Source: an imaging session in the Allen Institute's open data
# Two familiar pictures suppress VIP interneurons even in a running mouse

VIP interneurons are known as the cortical cells that switch on when a mouse runs. In this mouse, what was on the screen mattered too. She was meeting six pictures for the first time, mixed with two that she knew from training. While she ran with a new picture on the screen, the VIP cells of four visual areas were at their most active of the task. When a known picture replaced it, they lost about two thirds of that activity, although her pupil stayed just as wide.

Because old and new swapped about a hundred times, the same cells can be watched entering and leaving this quiet state. They entered it within one flash, and its depth differed between areas. Over the hour, their responses to the new pictures faded.

## The circuit and the experiment

VIP cells, named for the vasoactive intestinal peptide they make, are inhibitory neurons that mainly inhibit other inhibitory neurons. Their chief targets are somatostatin cells, which restrain the dendrites of excitatory pyramidal cells and inhibit VIP cells in return. Active VIP cells are therefore thought to release pyramidal cells from inhibition, favouring strong responses and plasticity (see Millman et al., 2020, eLife). Earlier work compared whole sessions of novel and familiar pictures. Novel pictures drove VIP cells. Familiar ones suppressed them, and the cells ramped up when an expected picture was left out (Garrett et al., 2020, eLife).

This Allen Institute session followed 114 VIP cells in a six-month-old female, head-fixed on a running wheel, using two-photon imaging of the calcium indicator GCaMP6f. There were 32 in primary visual cortex (V1), 30 in the lateromedial area (LM), 26 in the anterolateral area (AL) and 26 in the anteromedial area (AM). Each area was sampled at two depths, between 130 and 273 µm.

A picture flashed for 0.25 s every 0.75 s, and the mouse earned water by licking when it changed, typically after about ten seconds. Occasionally a flash was omitted. Five minutes of grey screen preceded and followed the hour-long task.

The mouse divided the hour into three parts herself. For 36 minutes she mostly sat and worked. She caught 73 of 99 changes, though impulsively, for she also licked on 6 of 13 sham changes. Then she gave up and ran for much of the next 14 minutes. For the last ten she rested.

Below, "activity" is mean fluorescence above a cell's resting level, in percent (ΔF/F); for the run, that level is taken from before and after it. A "flash response" is the further rise 0.15–0.35 s after a picture appears. A "series" is an unbroken sequence of flashes of one picture. All measurements come from this one session. Error bars are 95% intervals and shaded bands are standard errors.

## 1. Nearly every VIP cell separates new from old

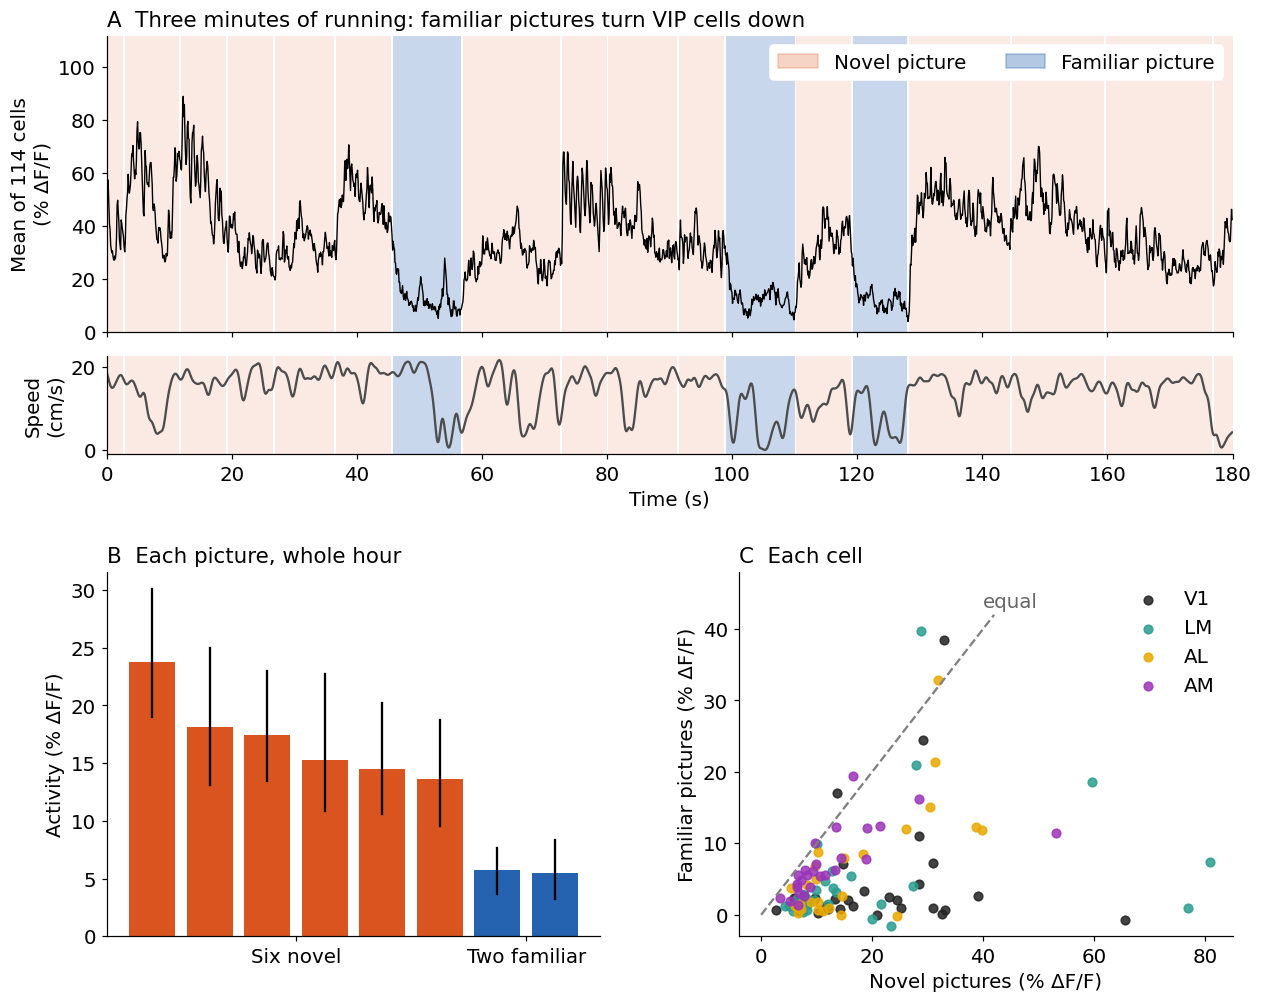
Activity averaged 17.0% during novel pictures and 5.6% during familiar ones. The six novel pictures gave between 13.6% and 23.7%, and the two familiar ones gave 5.7% and 5.5% (panel B). Of the 114 cells, 108 were more active for novel pictures than shuffled picture labels would allow. None reliably preferred the familiar pair. For 84 cells, the two familiar pictures were the two least effective of the eight.

Novel flashes excited 102 cells, and the response reached half its height in 0.10–0.13 s. Familiar flashes excited only a few cells, mostly in AM.

Behaviour does not explain the gap. The mouse did sometimes slow during familiar pictures, as in panel A. But when she ran faster than 10 cm/s, at nearly equal speed and pupil size, activity was 43% for novel pictures and 13% for familiar ones. Brain motion was similar for both kinds. The gap survived stronger subtraction of the surrounding tissue's glow, and removal of cells that might have been counted twice.

The cells were not simply novelty alarms. Their joint pattern identified which of the six novel pictures was showing on 85% of held-out flashes, where chance is 17%. One picture was the favourite of 53 cells. The likely basis is broad, picture-specific excitation from nearby pyramidal cells, which experience has either weakened or covered with inhibition for the known pictures.

## 2. Familiar pictures hold the cells below their grey-screen level

A familiar picture did more than fail to excite. With the mouse still and her pupil mid-sized, activity was 7.9% on the grey screen before the task and 13.5% on the grey screen after it. During familiar pictures it was 1.2%. In all, 110 cells were quieter during familiar pictures than on grey. Novel pictures in the same calm state gave 7.3%, falling from about 10% early in the hour to 5% late. So in a calm mouse, much of the apparent enhancement by novelty was an absence of suppression.

Twenty cells showed a distinct dip after each familiar flash. Fourteen of these were excited by novel flashes, so their response changed sign with the picture. The count is probably low, because a nearly silent cell has little calcium to lose.

Seven cells dipped even after novel flashes. Three of them lay in the deeper V1 field, though one of those may be contaminated by a cell imaged above it. There, at 273 µm, novel flashes excited only 5 of 10 cells, against 21 of 22 at 173 µm. The other areas were imaged less deeply and showed no such drop. A deeper, picture-suppressed kind of VIP cell is possible, but ten cells cannot establish it.

Somatostatin cells are the natural suspects for the suppression. In layer 4 of V1 they become more active as a grating grows familiar over days (Hayden et al., 2021, Journal of Neuroscience). They were not recorded here, and a withdrawal of excitation could look the same.

## 3. Arousal amplifies what the picture allows

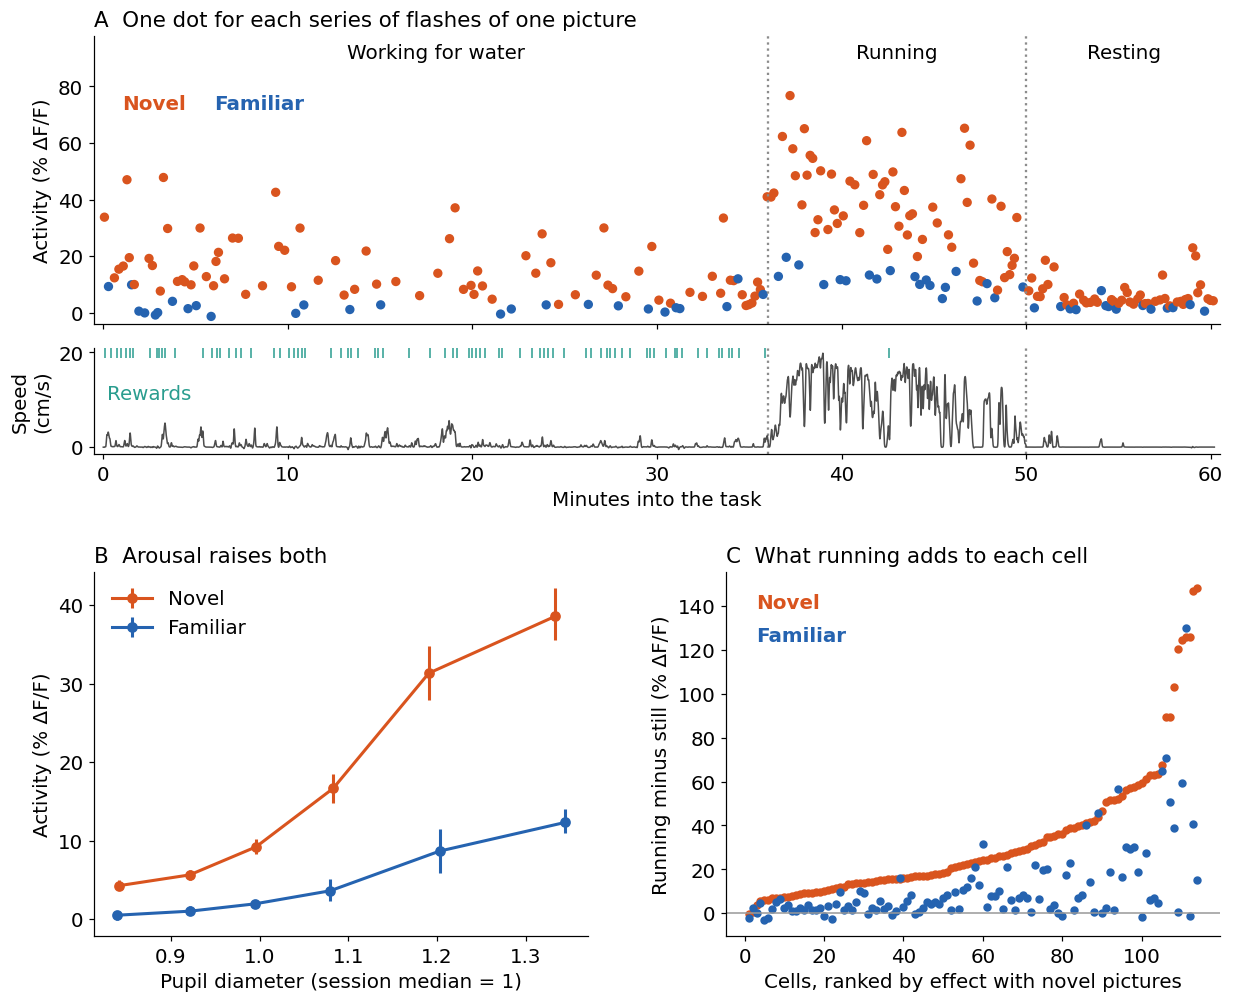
Running, nearly all of it in the one late bout, raised activity during novel pictures from 9% to 42%. During familiar pictures it raised activity from 1.6% to 13%, about a third of the absolute gain. Familiar pictures thus limited the effect of running without abolishing it. They left the VIP cells of a running mouse about as active as those of a calm mouse facing a grey screen.

During novel pictures, running reliably increased activity in 111 cells and decreased it in none. The median cell gained 23 percentage points, and the middle 80% of cells gained between 8 and 63 (panel C). During familiar pictures about 80 cells still gained reliably and four were suppressed, but the median gain was only 5 points. Cells differed widely: 34 gained more than 10 points, while 33 gained less than 2. In the upper V1 field the median cell gained 36 points with novel pictures and under 2 with familiar ones. The same cell could thus look strongly or barely modulated by running, depending on the picture.

Speed itself mattered little. Within the run, novel-picture activity was 42% at 5–10 cm/s, 44% at 10–15 cm/s and 42% at higher speeds. Nor was running necessary. In the still mouse, activity rose from 5.9% with a small pupil to about 20% with a wide one. Pupil size alone predicted 49% of the flash-to-flash variance in population activity on held-out series. Familiarity alone predicted 8%. Together, with one scaling the other, they predicted 70%.

Reward did not lift the suppression, although it recruits VIP cells across the cortex in other tasks (Szadai et al., 2022, eLife). After 16 rewarded changes to a familiar picture, the mouse licked hard and her pupil widened by about a tenth. Yet activity 1.5–3.75 s later was only 4.1%, against 3.1% after 11 missed changes. With novel pictures the figures were 19.5% and 11.9%, although the pupil was already wider before those successes.

Acetylcholine is a plausible source of the gain. Cholinergic axons in visual cortex signal whether a mouse is moving more than how fast (Yogesh and Keller, 2024, eLife), which matches the plateau with speed. If such input brings VIP cells towards threshold, it would yield many spikes when a picture also excites them and few when a picture holds them down. Some of the apparent amplification may also come from the indicator, which under-reports sparse firing.

## 4. Suppression arrives at once but seems to lift slowly

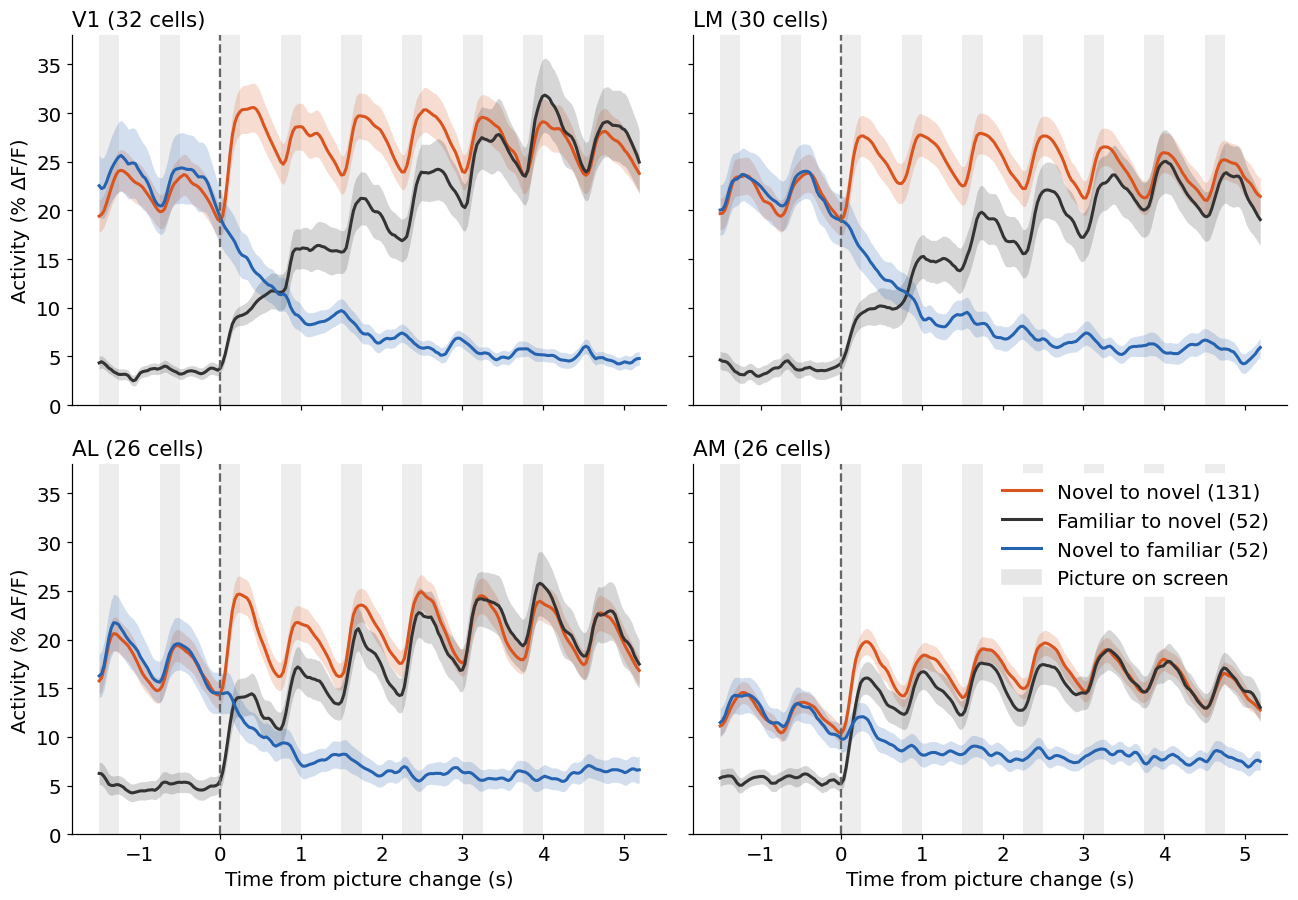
A familiar picture acted on its first flash. During the run, firing inferred from the calcium signal fell by about 85% within the first 0.75 s of a change from novel to familiar. The slower fall of the blue curves is probably mostly calcium clearing from the cells.

Recovery looked slower. One might expect a novel picture to be most striking straight after a familiar one, but V1 cells did the opposite. Their first flash response was 5.1% when the preceding picture was familiar and 10.3% when it was another novel one, although five cells supplied three quarters of that difference. In LM the values were 4.7% and 7.5%. Pupil size was the same in both cases. Activity then climbed in steps and caught up at about the fifth flash, 3 s later. Inferred firing in both areas was also reduced for the first three flashes. The first response showed no reliable handicap in AL (8.6% against 9.5%) or AM (9.1% against 7.9%).

When one novel picture followed another, the cells adapted in the ordinary way. On unrewarded changes the first flash gave a response of 8.1%, and the next few gave 2–4%. In long series during the working period, the response sank from 5.4% to 2.2% over about 20 s, while the pupil narrowed slightly.

The slow recovery could mean that the circuit remembers its recent state for a few seconds. My guess is that mutual inhibition between VIP and somatostatin cells lets whichever side is winning hold on. But the indicator brightens less for each spike in a cell that starts from silence, and even a mild nonlinearity of this kind would account for most of the first-flash handicap. Electrical recordings would be needed to tell the two apart.

## 5. Suppression is weakest in AM

Over the whole hour, familiar pictures left V1 cells with 22% of their novel-picture activity and LM cells with 26%. AL cells kept 39% and AM cells kept 56%. AM still preferred novelty, in 23 of its 26 cells, and familiar pictures still held it to about half its grey-screen level. But it largely lacked the signs of suppression timed to each flash.

None of the 20 cells that dipped after familiar flashes lay in AM. A change to a familiar picture even gave a small rise in AM (1.6%), while activity fell in the other three areas. AM cells also seldom ramped up when a flash was omitted. Under the conditions that favoured such ramps, described below, 2 of 26 AM cells did so, against 50 of 88 elsewhere.

These differences would follow from a single cause: pictures evoke less inhibition of VIP cells in AM, leaving less to rebound from. That is a guess. Each area was sampled at one site, so the part of the picture that each site viewed could also matter.

## 6. The response to novelty fades within the hour

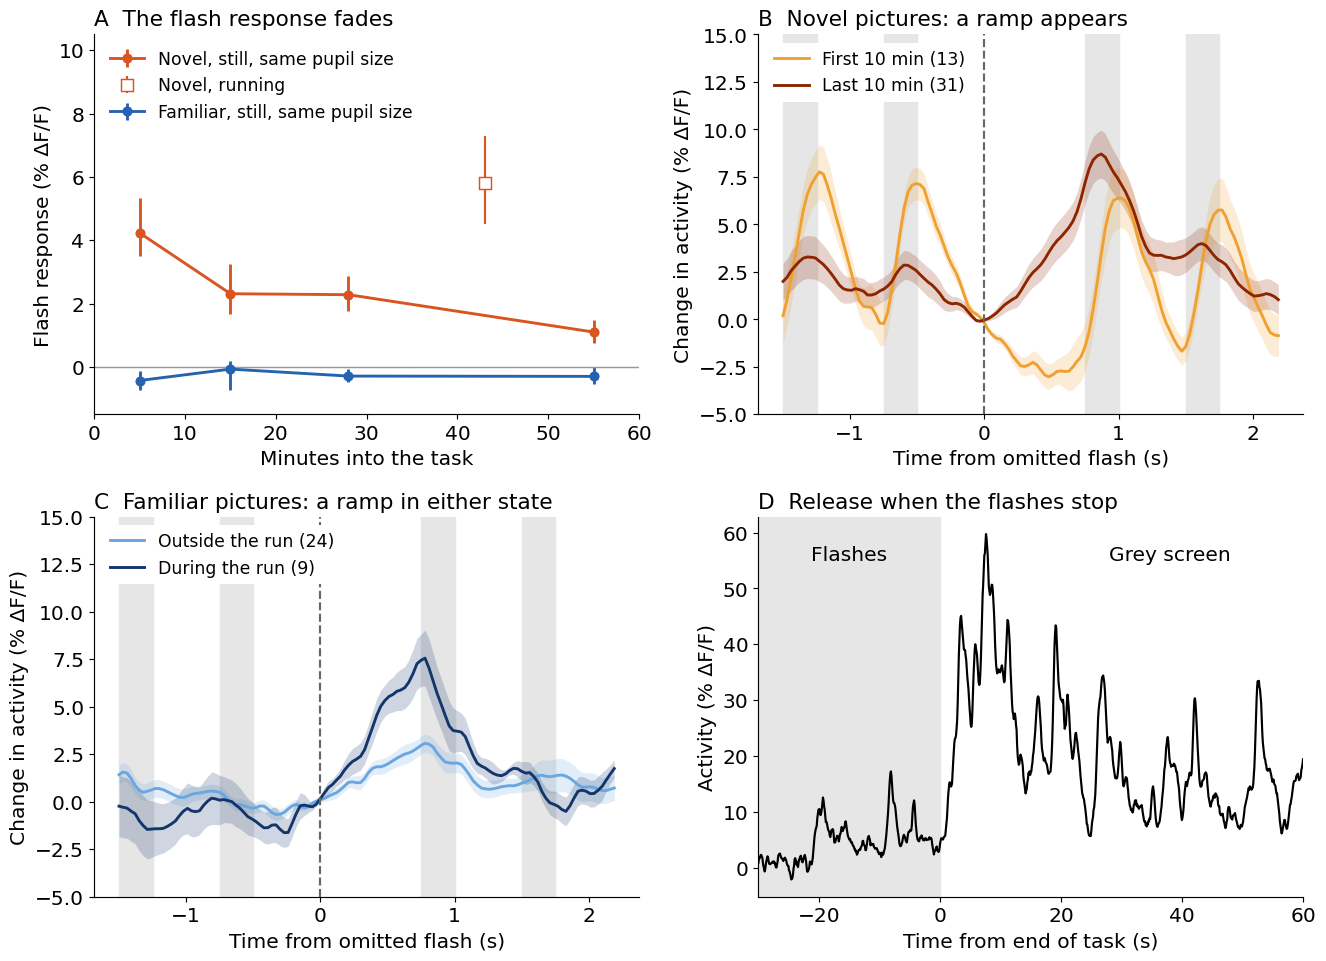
With the mouse still and her pupil held to the same middle range, the novel flash response was 4.2% in the first ten minutes. It was 2.3% from minute 10 to minute 36, and 1.1% in the last ten minutes (panel A). It fell for all six pictures and in 92 of the 102 excited cells. V1 lost the most, going from 5.5% to 0.2%, while the other areas kept a third to a half.

Series ran longer in the middle period, allowing more adaptation, but their third to tenth flashes alone showed a similar decline (5.3%, 3.3% and 1.3%). About two fifths of the response was thus gone while the mouse was still working, so giving up cannot be the whole explanation. Bleaching or loss of focus is also unlikely. The typical cell's baseline brightness barely changed, and the cells were more active on the final grey screen than on the first.

The new pictures had not become old ones, however. Running, late in the hour, brought the flash response back to about 6%. That was half of the 11.9% seen in aroused moments of the first ten minutes, but far from the negative response to familiar pictures. Even during the final rest, after some 470 to 560 flashes of each, novel pictures sustained three times the activity of familiar ones (6.6% against 2.2%).

The fading may be the first stage of the plasticity that produces full suppression over days. With no fresh pictures introduced late, it cannot be separated from general habituation or waning motivation.

## 7. A response to missing pictures emerges as the flash response fades

When a familiar flash was omitted, activity climbed through the gap until the next picture cut it off. This ramp averaged 3.6% and appeared on 30 of 33 omissions (panel C).

Novel pictures showed no such ramp at first. In the first ten minutes, activity fell by 2.6% during an omission and rose on only 3 of 13 occasions. In the last ten minutes it rose by about 5%, and did so on 29 of 31 (panel B). By then a missing picture moved the cells more than four times as much as a present one. Of the 24 cells that ramped reliably at the end, 20 had been excited by the flashes at the start.

The early fall was probably calcium decaying from the previous response, for inferred firing did not drop. Allowing for preceding activity and pupil size, the ramp still grew by 0.8 points per ten minutes (95% interval 0.2–1.4). That need not reflect learning of the new pictures, since the familiar ramp was also small at first (1.0% on seven early omissions, against 3.2% later outside the run). The ramp also depended on state. During the run, activity again fell when a novel picture was omitted, by 2.7%, while omitting a familiar one raised it by 6.4%.

The ramp need not be a prediction error. When the flashes stopped for good, after a novel picture, activity kept climbing. It went from 5.9% in the preceding minute to 38% between 2 and 12 s later (panel D). The mouse did not run or lick, and after a brief widening her pupil was slightly smaller than before. This happened only once, but a second observation agrees with it. The cells with the largest omission ramps tended to be those most released by a grey screen (rank correlation 0.56).

The simplest reading is that each flash both excites and inhibits VIP cells, and that a gap lets them escape the inhibition. Electrical recordings in this task likewise attribute cortical ramps to the aftereffect of the previous picture (Nitzan and Buzsáki, 2025, Science Advances).

## What this suggests about the circuit

In this mouse, the VIP population behaved like a gate with two controls. The picture set how far it could open, and arousal set how far it did. If VIP cells release pyramidal cells as is generally thought, arousal would favour the processing of unfamiliar scenes more than that of well-learned ones.

The mouse could report a change while the gate was closing, though less reliably. She caught 14 of 25 changes to familiar pictures (56%) and 59 of 74 changes to novel ones (80%), while licking to about 30% of comparable unchanged flashes. Whether VIP cells contributed to that advantage is unknown. They were most active after she had stopped working.

The main uncertainty is that familiarity rests on two pictures. Strong visual contrast can itself suppress VIP cells (Millman et al., 2020), and any given pair would rank lowest of eight by chance one time in 28. The size of the gap and the agreement with earlier work favour experience as the cause. A mouse for which the same two pictures were new would settle it.

